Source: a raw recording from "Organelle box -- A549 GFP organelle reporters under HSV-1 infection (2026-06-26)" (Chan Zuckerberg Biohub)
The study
Live human A549 lung adenocarcinoma cells, each well carrying one GFP-tagged organelle marker, are left uninfected or infected with mCherry-tagged herpes simplex virus 1 (HSV-1) at MOI 3 and imaged on a spinning-disk confocal every 3 h.

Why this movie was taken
It is one of 32 infected fields (wells B5 and C5) with this marker, alongside 9 uninfected fields (well A5); it was not chosen for what it shows and may be uneventful. This field is from infected well B5. Top left: GFP-tagged G3BP1, a marker for stress granules (maximum projection, which may not span the whole cell depth). Top right: label-free phase, one plane. Bottom left: the virus's mCherry, which fills infected cells, one plane. Bottom right: Hoechst (DNA), one plane. Seven frames, at 0, 3, 6, 9, 12, 15 and 18 h after virus was added; 0.352 µm per pixel. Cells can move, divide or detach unseen between frames. Contrast is fixed, gamma is 0.7 and the brightest parts can saturate; bleaching, drift and focus are uncorrected. Fields of one well may overlap and are not independent replicates.

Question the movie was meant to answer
Do the G3BP1 signal, cell shape, nuclear DNA and viral mCherry change over 18 h after virus is added and, if so, when and in which cells?

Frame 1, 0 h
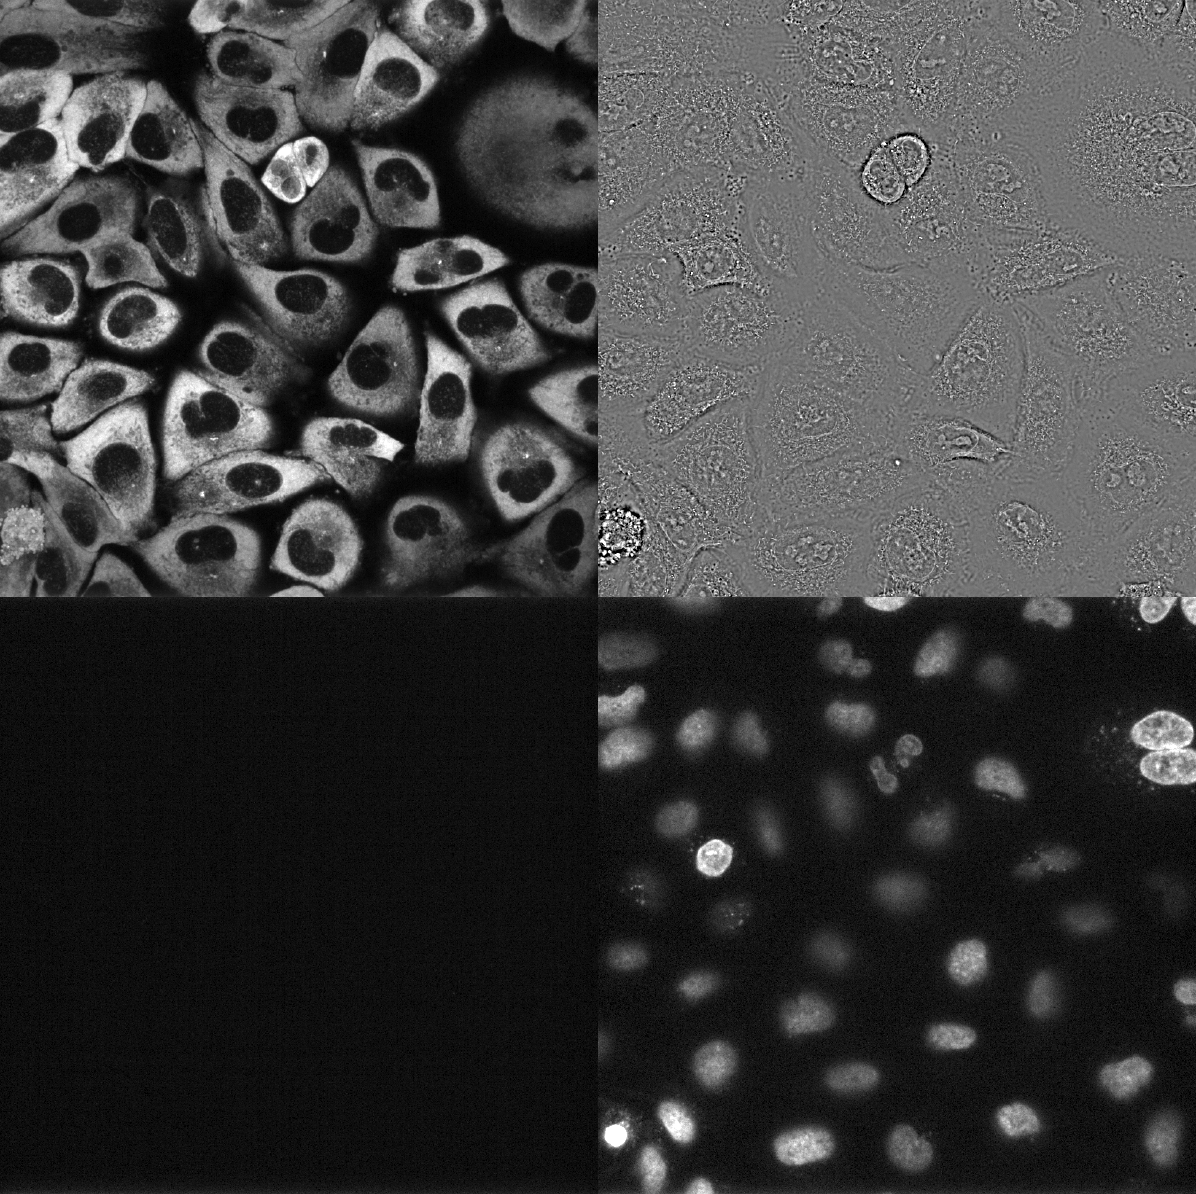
G3BP1 is an RNA-binding protein that shuttles little into the nucleus and normally stays dispersed in the cytoplasm. When translation initiation stalls, for instance after PKR senses double-stranded RNA and phosphorylates eIF2α, untranslated mRNAs are released and G3BP1 condenses with them into stress granules. HSV-1 enters, delivers its genome to the nucleus and makes proteins in waves. In other work, its ICP34.5 and Us11 counter the PKR pathway and its vhs nuclease degrades mRNA, so wild-type virus often suppresses granules. The experiment asks which side prevails here, and how cell shape and chromatin follow.

At 0 h these A549 cells look unstressed: G3BP1 fills the cytoplasm smoothly and spares the nuclei, with only occasional small bright specks in a few cells, too sparse to suggest a general stress response. No mCherry is detectable, as expected before viral gene expression; it does not show which cells have bound virus. Most cells are spread and flat, with oval or lobed nuclei. Expression varies, and a very large, dim cell appears to have two nuclei. A rounded, G3BP1-rich pair has small, irregular nuclei, so it may be either recently divided or dying; a granular cell with intensely compact DNA is probably already dying. Both predate any viral effect.

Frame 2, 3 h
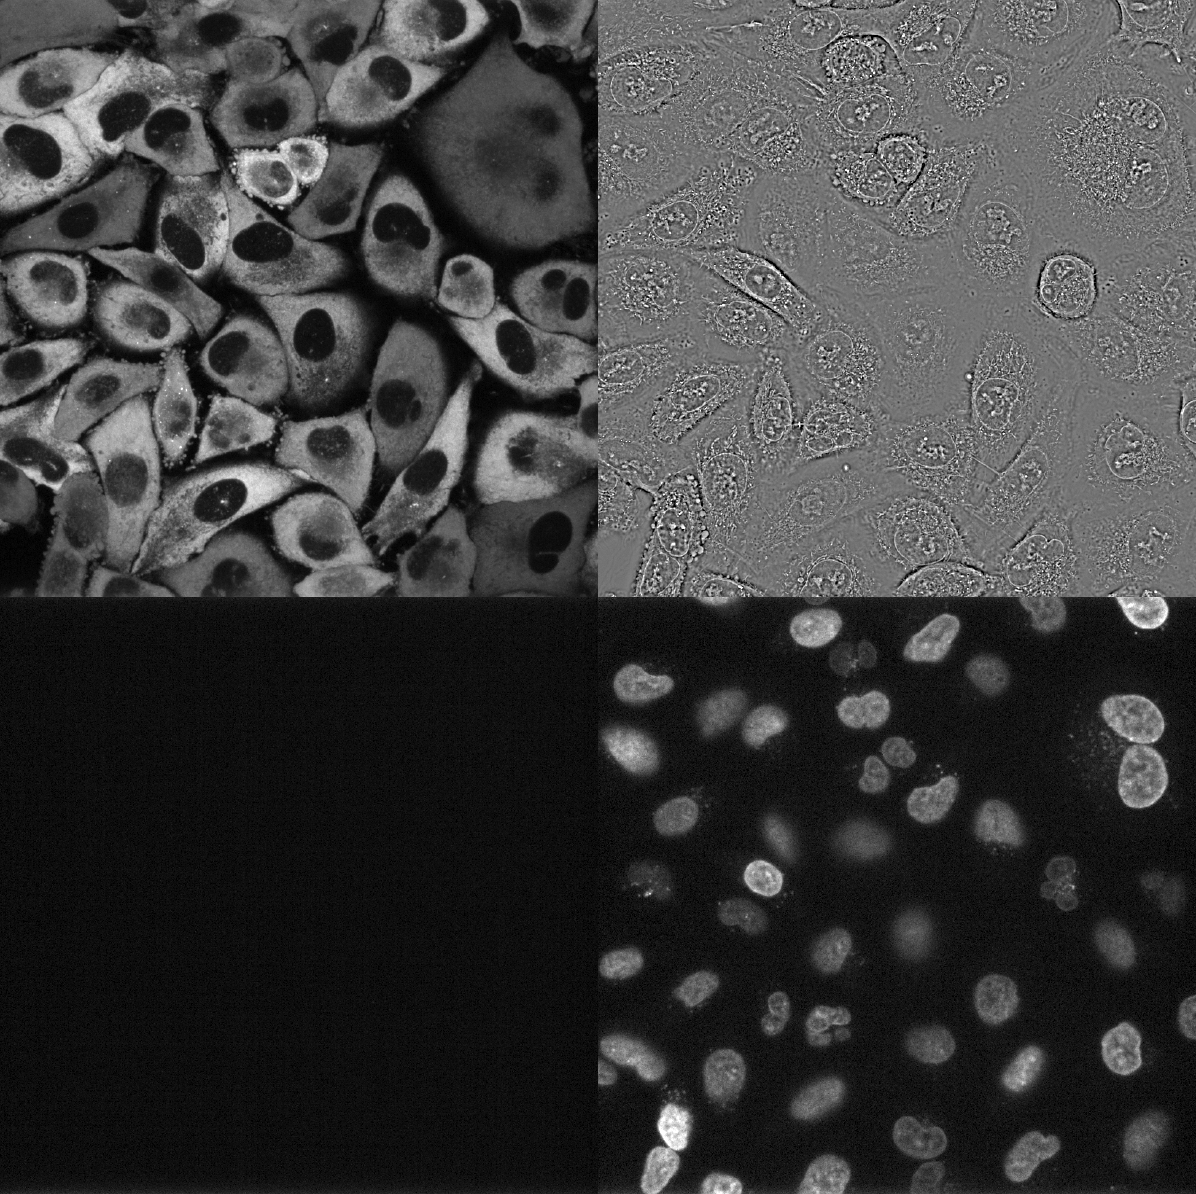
Infection has not yet produced a visible response: G3BP1 remains dispersed in the cytoplasm of nearly every cell and no mCherry is detectable. At 3 h, HSV-1 genomes may already be in nuclei with immediate-early genes active, but the reporter may not yet have accumulated enough to show this. One slender cell holds several bright G3BP1 specks, possibly small stress granules, but others had isolated specks at 0 h, so this is no general translation arrest.

The changes in shape look mostly like ordinary turnover. The rounded pair has begun to spread, with a fringe of small blebs, and keeps two small nuclei, which favours recent division over death. The slender cell and its neighbour also have blebbed edges and small, lobed nuclei, so they may be new daughters, although no division was caught. Another cell has rounded up around a cluster of nuclear lobes, and the granular dying cell is gone from its place. Chromatin looks crisper, but better focus could explain that.

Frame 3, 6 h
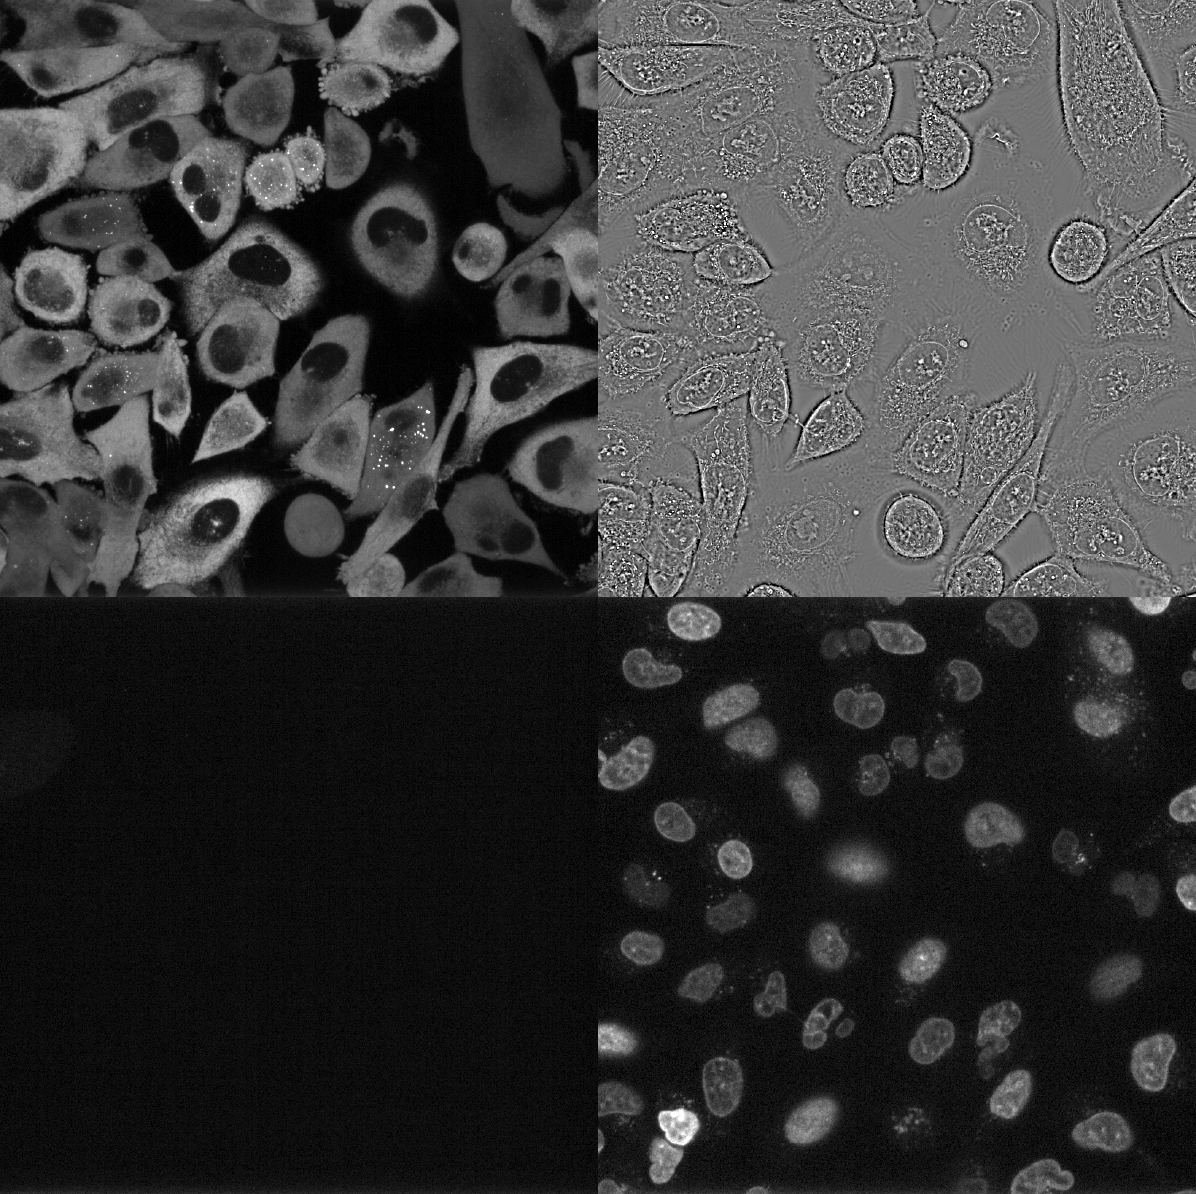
Some cells have now mounted a stress-granule response: G3BP1 has condensed into bright cytoplasmic foci in perhaps eight cells, most strikingly one near the lower middle with dozens, while many neighbours keep it dispersed. Foci this numerous suggest stalled translation initiation, probably through PKR and eIF2α, though neither is measured here. The slender cell has lost most of its earlier specks, so those were transient.

The first viral expression is just detectable as faint mCherry filling one large cell at the left edge, where G3BP1 stays largely diffuse. The granule-bearing cells show no mCherry; they may be infected but below detection, in an infection stalled by the host response, or uninfected and stressed.

Cells have also retracted, opening gaps in the layer, and the giant binucleate cell has narrowed. Two uninfected fields of this line instead fill in over these hours, so this is probably early cytopathic rounding or virus-associated stress. DNA already weighs toward the rim in a few mCherry-negative nuclei, which it does not in the uninfected fields, although nuclei lifted through the focal plane as cells round could contribute. The small pair has rounded again, blebbed and gained granules, weakening my recent-division reading. One smooth sphere with G3BP1 throughout and no distinct nucleus may be mitotic.

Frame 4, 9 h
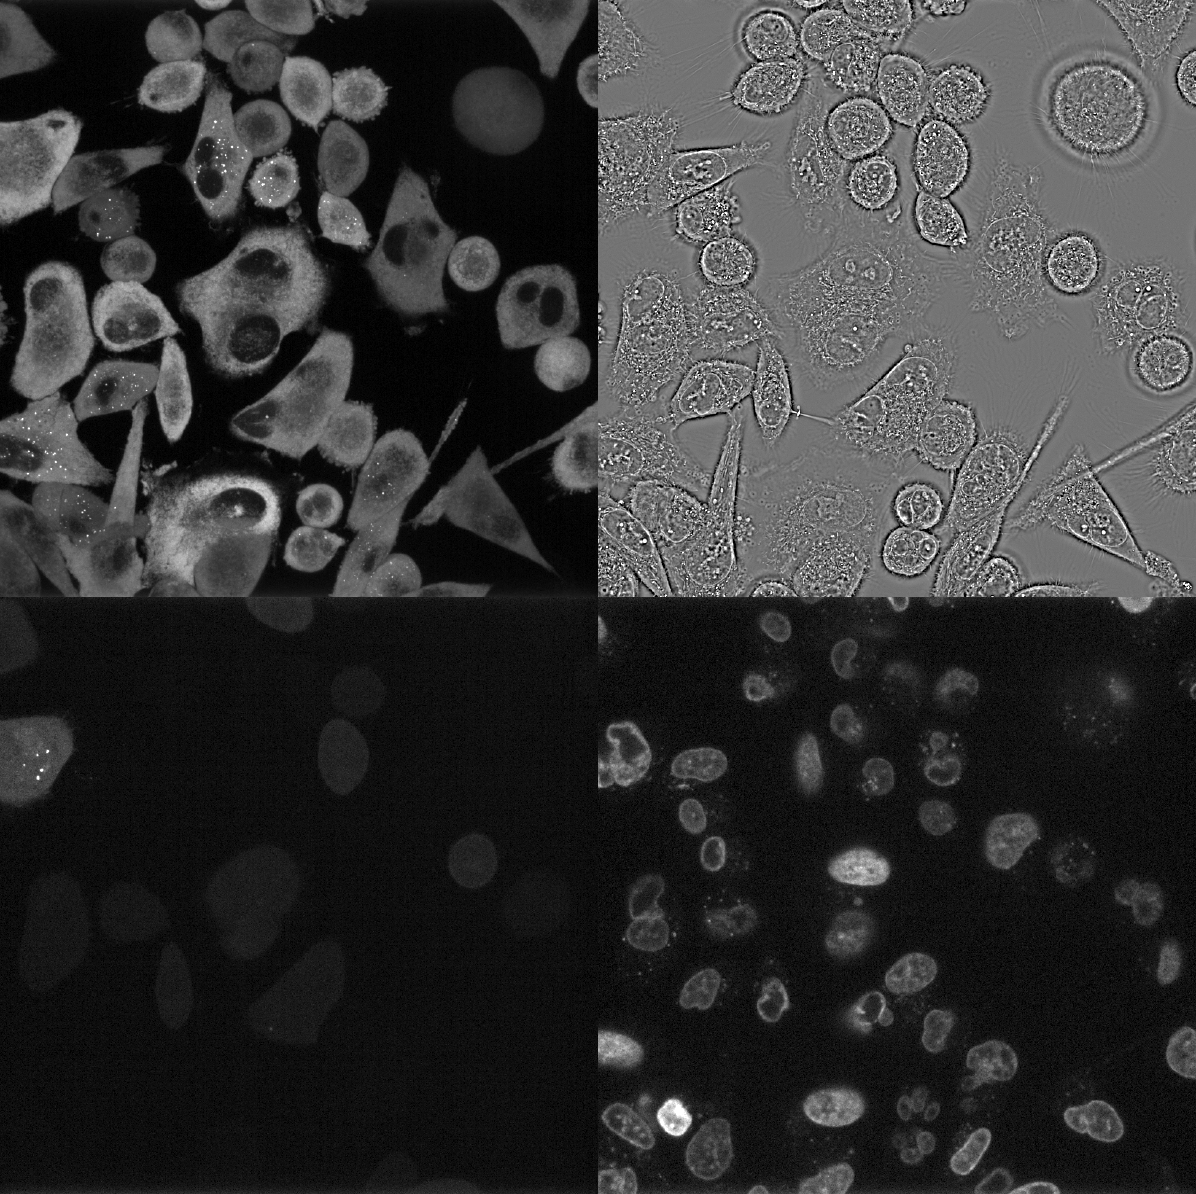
Viral expression has spread to about fourteen cells, and it largely segregates from the stress response: most mCherry-positive cells keep G3BP1 diffuse, and most of the eight or nine granule-bearing cells show no detectable mCherry. The exception is a rounded cell at the bottom edge that holds both foci and faint mCherry. HSV-1 may be blocking granule assembly where its genes run well, or a translation arrest may be holding back both virus and reporter; granule cells could also be uninfected. The cell with dozens of foci now holds fewer, dimmer ones.

The left-edge cell leads, with brighter mCherry, some mCherry puncta and a hollowed nucleus with DNA pushed to its rim, probably by viral replication compartments. A few smaller nuclei are also rimmed, including one in a small rounded mCherry-negative cell at left, so the nucleus may change before the reporter shows, unless rounding alone gives that look.

Three pairs of neighbours that had separate outlines at 6 h now each share one continuous cytoplasm with two nuclei, all mCherry-positive. This suggests fusion by viral glycoproteins. In the central pair one half still has brighter mCherry, with a visible step between them, so mixing is incomplete or the cells overlap.

Rounding spreads even among mCherry-negative cells, including the giant one, now a sphere. The smooth sphere has been replaced by two small cells with lobed nuclei, supporting mitosis, probably abnormal.

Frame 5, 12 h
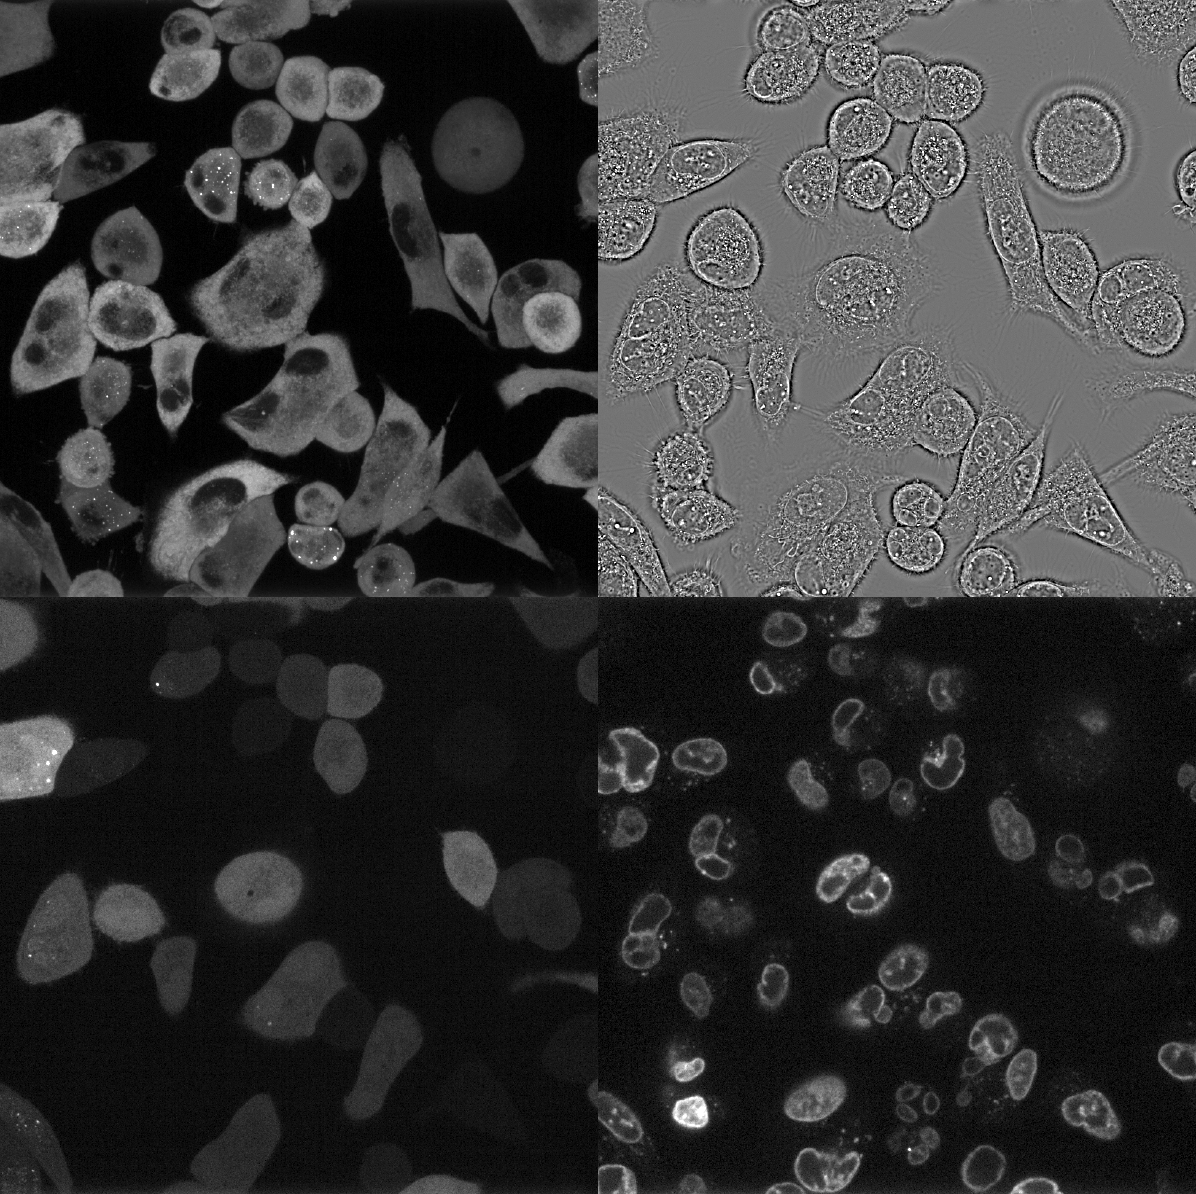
Viral expression has jumped: more than thirty cells now contain mCherry, including faint signal in the giant sphere and in the triangular cell near the bottom, and the 9 h positives are brighter. Chromatin is changing with it. More nuclei have DNA at the rim around a hollow interior, probably displaced by replication compartments, as described in other HSV-1 infections (PMC6832731). Near the bottom, a positive cell has a hollowed nucleus while its mCherry-negative neighbour keeps even chromatin.

Most granule-bearing cells still lack mCherry, but the split is breaking down in both directions. The lower-middle cell with foci at 9 h is now clearly positive and has lost most of them. Conversely, a rounded cell at the upper right edge, barely positive and without clear foci at 9 h, now has stronger mCherry and bright new granules, so viral expression does not prevent their assembly. The rounded bottom-edge cell keeps both. At lower left, two granule cells without mCherry have retracted over compact, bright DNA; one of those nuclei has been bright since the start, so it need not signal new death.

The central cell's two nuclei have moved side by side, consistent with clustering in shared cytoplasm. Two mCherry-negative neighbours at left may also have merged, with fewer foci, though overlap remains possible. Near the right edge, a round cell that only touched its binucleate neighbour at 9 h now overlaps it.

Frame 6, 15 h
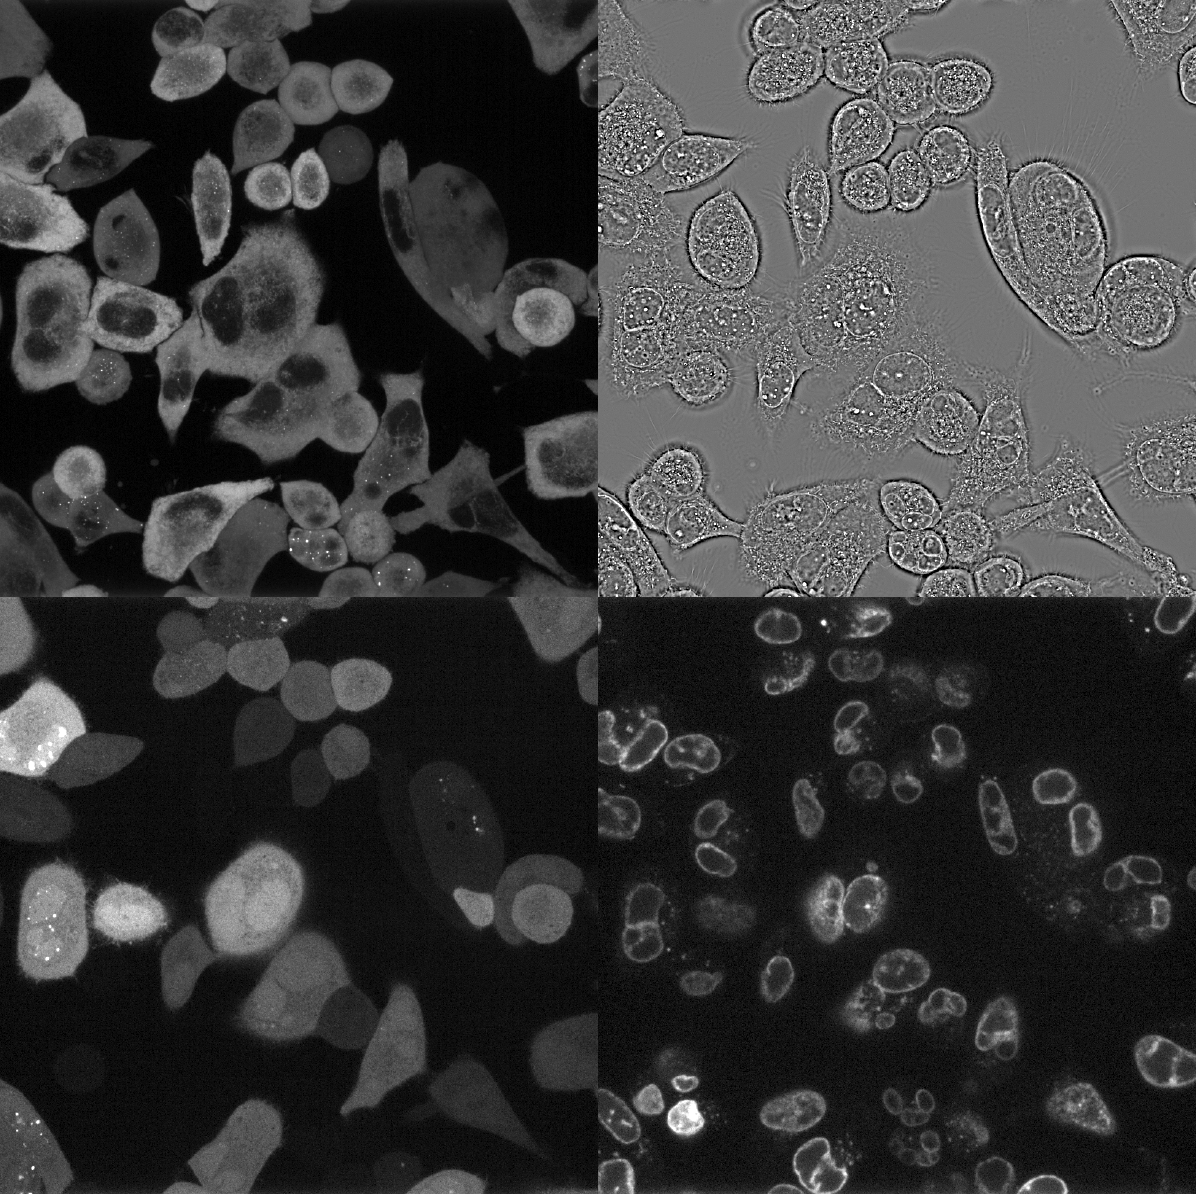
Viral expression has deepened and spread to nearly forty cells. The left-edge, central and neighbouring positive cells are much brighter, and in the fused cells the nuclei stand out above the cytoplasm, suggesting that tagged protein accumulates there. mCherry puncta are larger or appear in more cells, probably as viral protein or tagged particles accumulate. The triangular cell near the bottom has brightened, and its DNA has become patchy, suggesting viral remodelling of the nucleus.

The granule response is mostly waning, often around the time mCherry appears. A small rounded upper cell and a left-edge cell are newly positive with few foci left, and the upper of the two lower-left granule cells is faintly positive with weaker foci. A second rounded upper cell has lost nearly all its foci while mCherry is at most borderline, and its neighbour has re-spread with fewer, so clearance need not wait for a bright reporter. Yet the positive cell at the upper right edge keeps its foci, and foci also lie within an mCherry-positive lower-middle cell; exclusion is not absolute.

Rounding can reverse: the giant cell appears to have settled beside the slender one, elongated, with brighter mCherry and two nuclei in focus, both with DNA at the rim. At lower left, the cell with the compact bright nucleus keeps its foci and stays mCherry-negative, with no sign of fragmentation. The round cell near the right edge now sits within a crescent-shaped neighbour.

